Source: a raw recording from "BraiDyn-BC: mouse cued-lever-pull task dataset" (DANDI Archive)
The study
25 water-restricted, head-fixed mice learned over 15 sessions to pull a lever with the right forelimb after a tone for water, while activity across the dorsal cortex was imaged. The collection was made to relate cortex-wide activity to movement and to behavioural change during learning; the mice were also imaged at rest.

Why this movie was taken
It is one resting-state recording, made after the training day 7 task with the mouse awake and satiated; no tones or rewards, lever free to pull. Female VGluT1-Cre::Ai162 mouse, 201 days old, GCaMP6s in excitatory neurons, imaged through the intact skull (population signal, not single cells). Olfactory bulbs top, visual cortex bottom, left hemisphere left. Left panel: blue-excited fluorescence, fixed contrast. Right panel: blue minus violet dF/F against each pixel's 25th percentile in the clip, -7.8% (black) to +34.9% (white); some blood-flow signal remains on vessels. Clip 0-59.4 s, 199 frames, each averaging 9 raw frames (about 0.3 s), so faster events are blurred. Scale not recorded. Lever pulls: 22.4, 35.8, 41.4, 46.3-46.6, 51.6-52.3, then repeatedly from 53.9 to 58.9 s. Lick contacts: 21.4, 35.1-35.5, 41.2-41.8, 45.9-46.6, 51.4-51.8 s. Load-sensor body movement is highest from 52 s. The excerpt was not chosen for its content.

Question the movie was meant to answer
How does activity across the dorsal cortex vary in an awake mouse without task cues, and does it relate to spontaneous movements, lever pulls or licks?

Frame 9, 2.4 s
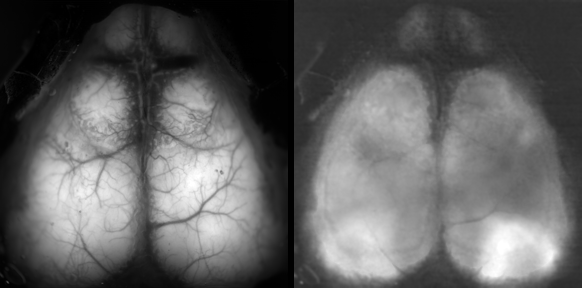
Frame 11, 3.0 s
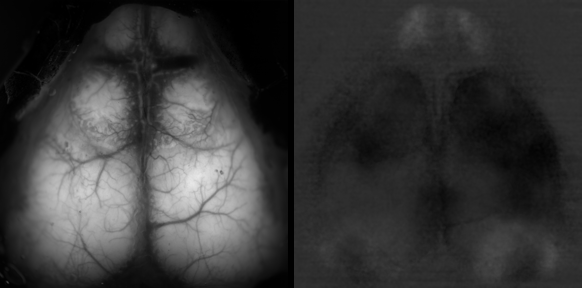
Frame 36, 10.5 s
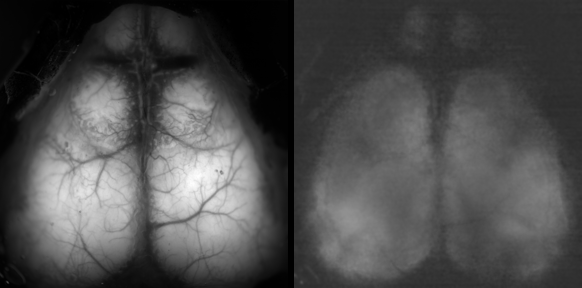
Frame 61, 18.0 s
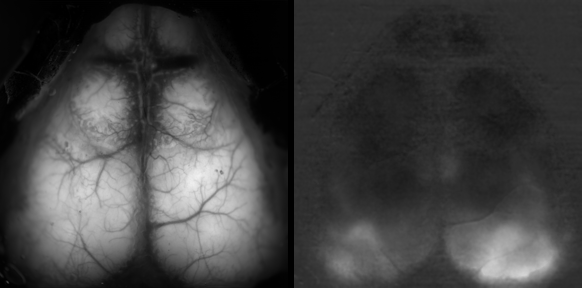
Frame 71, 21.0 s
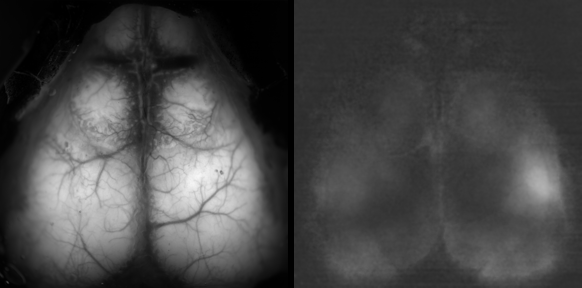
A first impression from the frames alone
After a strong visual activation, visual cortex tends to sit out the next cortex-wide event. Seen: visual cortex peaks at 2.4 s and is low in the 4.5 s event; it leads at 9.9 s and is partly low around 11.4-11.7 s and largely spared at 13.2 and 14.7 s; it exceeds the display ceiling at 27.0 s, is low by 28.5 s, lags at 30.0 s and is still in a trough at 31.5 s while frontal and somatosensory cortex activate strongly. Inference: local recruitment may leave an area-specific refractory state (recurrent inhibition, synaptic depression or reduced thalamic drive) that decides which areas join the next shared drive. Delayed local blood inflow, imperfectly corrected, would look similar. The notes treat the changing leaders as separate cases and do not propose this history rule.

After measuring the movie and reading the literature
Visual cortex joins shared brain events unevenly
In one minute of rest in one mouse, visual cortex was weak in 9 of 19 shared brain events; it was no more likely to be weak in the event right after a strong visual one (3 of 6) than after others (5 of 12), although a looser slump over several seconds remains possible in this clip.

The tests that came out against or were impossible come first. In this clip, visual cortex was weak in the next event after 3 of 6 strong visual events and after 5 of 12 others, so the titled rule fails its direct count. The lag-1 test was also negative (r -0.23, shuffled mean -0.06, p 0.24), though its power was only 0.65 for a true correlation of -0.5. Full 10-minute sessions and optogenetic activation could not be tested here; any refractory mechanism is untested.

What is seen: brief events brighten most of the dorsal cortex of this mouse, and the visual areas join unevenly. They dominate at 2.4, 10.2 and 27.0 s and barely join at 0.9, 8.4, 14.7 and 31.5 s. At 31.5 s frontal, hindlimb and lateral cortex reach 17-19% and visual cortex -1.2%. Blue light alone shows the same (-0.6% visual, 18.2% frontal), so blood-flow correction did not create it. Nor could a fixed baseline or 0.3-s averaging, though clipping hides the full size of the 27.0 s peak. The reader's details need correcting: visual cortex recovered to +2.3% at 30.0 s, then dipped anew; 30.0 s is weak everywhere; and at 11.4 s visual cortex still reached 10.9%. Two strongly visual events, at 27.0 and 42.0 s, came within about 3-6 s of strong visual activity.

One result favours the reader in weaker form. High visual activity in the several seconds before an event went with low participation (7 of 12 events against 1 of 6). Shuffling the order of whole events, which keeps the base rate, did not reproduce it (p 0.007 and 0.047; blue-only 0.147 and 0.020), and movement did not remove it. But it rests on five to seven visual episodes in one unselected minute, vanishes in shorter windows, is not significant within the first 16.8 s alone, and did not hold in both amplitude definitions in any of five other movies. Fatigue and a slow posterior-anterior alternation would look alike.

My reading (about 50%, inference) is loose coupling plus base rate: frontal-visual correlation was below frontal-lateral in 6 of 6 movies, and visual activity followed movement in 5 of 6. It explains the next-event pattern but not all of the several-second effect in this clip. The nearest paper opened, PMC10592480, reports anterior-posterior decoupling at rest and visual activation at locomotion onset. PMC7963484 finds the opposite sign of history dependence in developing visual cortex. Passages read in the dataset paper contain no such analysis. Only the unproven several-second bias is left as new.

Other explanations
1. Slow alternation of posterior- and anterior-weighted patterns, about 8-9 s (about 25%). For: V-residual autocorrelation slightly negative at 2-6 s and positive near 8.5 s; V peaks at 2.4, 10.2, 27.0, 36.0, 42.3 s; accounts for the windowed effect. Against: not tested for significance; V was also raised at 17.4-24 s; not general across movies.

2. Graded area-specific fatigue over seconds, the reader's idea in weakened form (about 18%). For: the same windowed effect (rho -0.70 baseline-subtracted, -0.61 peak, 5.1-s window); V low in 7 of 12 against 1 of 6. Against: 27.0 and 42.0 s are among those 12 yet strongly visual (ratios 2.06, 1.96); V >15% for 5.1 s in one run; restricted to 0-16.8 s it is not significant (-0.52 p 0.15; -0.40 p 0.29), and excluding lick/pull bouts gives -0.72 p 0.006 but -0.46 p 0.12 on peaks; absent elsewhere. Five to seven V episodes supply all history values. Inhibition, synaptic depression and thalamic drive are untested here.

3. Imperfect blood-flow correction (about 5%). For: implied violet follows V (r -0.84 at 0.9 s) and lowers corrected V at 30.0 s; the baseline-subtracted blue-only effect is weaker (p 0.147). Against: at 31.5 s implied violet is 0.6% and blue-only V is -0.6 with F 18.2; implied violet falls after V events, so subtraction raises V. Violet was inferred, not seen.

4. Display or processing artefact (about 2%). Clipping shrinks V peaks only; a fixed per-pixel baseline cannot create event-to-event changes; averaging 0.3 s blurs onsets and amplitudes but not a 1.2-6 s pattern.

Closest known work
Nearest: PMC10592480 (opened in passages). Awake wide-field imaging; fluctuating patterns across regions at quiet rest, anterior lateral frontal cortex less synchronised with posterior regions in sustained rest, visual cortex activated at locomotion onset. Same: anterior-posterior decoupling and movement-linked V. Differs: no event-to-event history rule in the passages read. Left as new: only the unproven several-second history effect.

PMC5401891 (opened in passages): voltage imaging from anaesthesia to awakening; S-to-V, S-to-RS and V-to-M global motifs. Same: visual-led and somatosensory-led global events. Differs: brain state; no rule for the next motif in the passages read.

PMC7963484 (opened in passages): developing mouse visual cortex; H-event amplitude correlates positively (r 0.44) with preceding activity over up to 300 s. Same: history dependence. Differs: opposite sign, before eye opening, minutes.

PMC7900541 (search listing only, not opened): Up/Down durations; a lead.

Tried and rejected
- Next-event regression, two amplitude definitions, four thresholds, two detectors, corrected and blue-only: none significant. Pooled over six movies: stat -0.10 against null -0.07 (p 0.38); other versions 0.02, 0.06, 0.09 (p 0.82-0.94).
- Single-movie next-event hits did not hold across definitions: rec_16130832 r -0.66 (p 0.01) baseline-subtracted but +0.51 on peaks; rec_16130704 -0.74 (p 0.03) in one peak version but -0.21 baseline-subtracted.
- Longer windows, by circular shift: rec_16131141 p(mean) 0.035, p(min) printed 0.0. By order shuffle: p(mean) 0.14, p(min) 0.007 baseline-subtracted; peak p 0.28 and 0.18; blue only none. rec_16130828: baseline-subtracted mean rho -0.50, p 0.053; peak 0.09. rec_16130832 runs the other way on peaks (+0.50). Baseline-subtracted amplitudes are biased low when V is already raised, seen as negative shuffle nulls.
- Shorter windows in the main clip are not significant (2.1 s mean -0.33 p 0.18; 3.0 s mean -0.12 p 0.64), so the effect depends on window.
- Control areas: F goes the other way (rho up to 0.48), HL near zero, Lat -0.35 on peaks, so it is not wholly V-specific.
- Onset order is unresolved at 0.3 s per frame; the script stopped at 48.9 s on an index error.

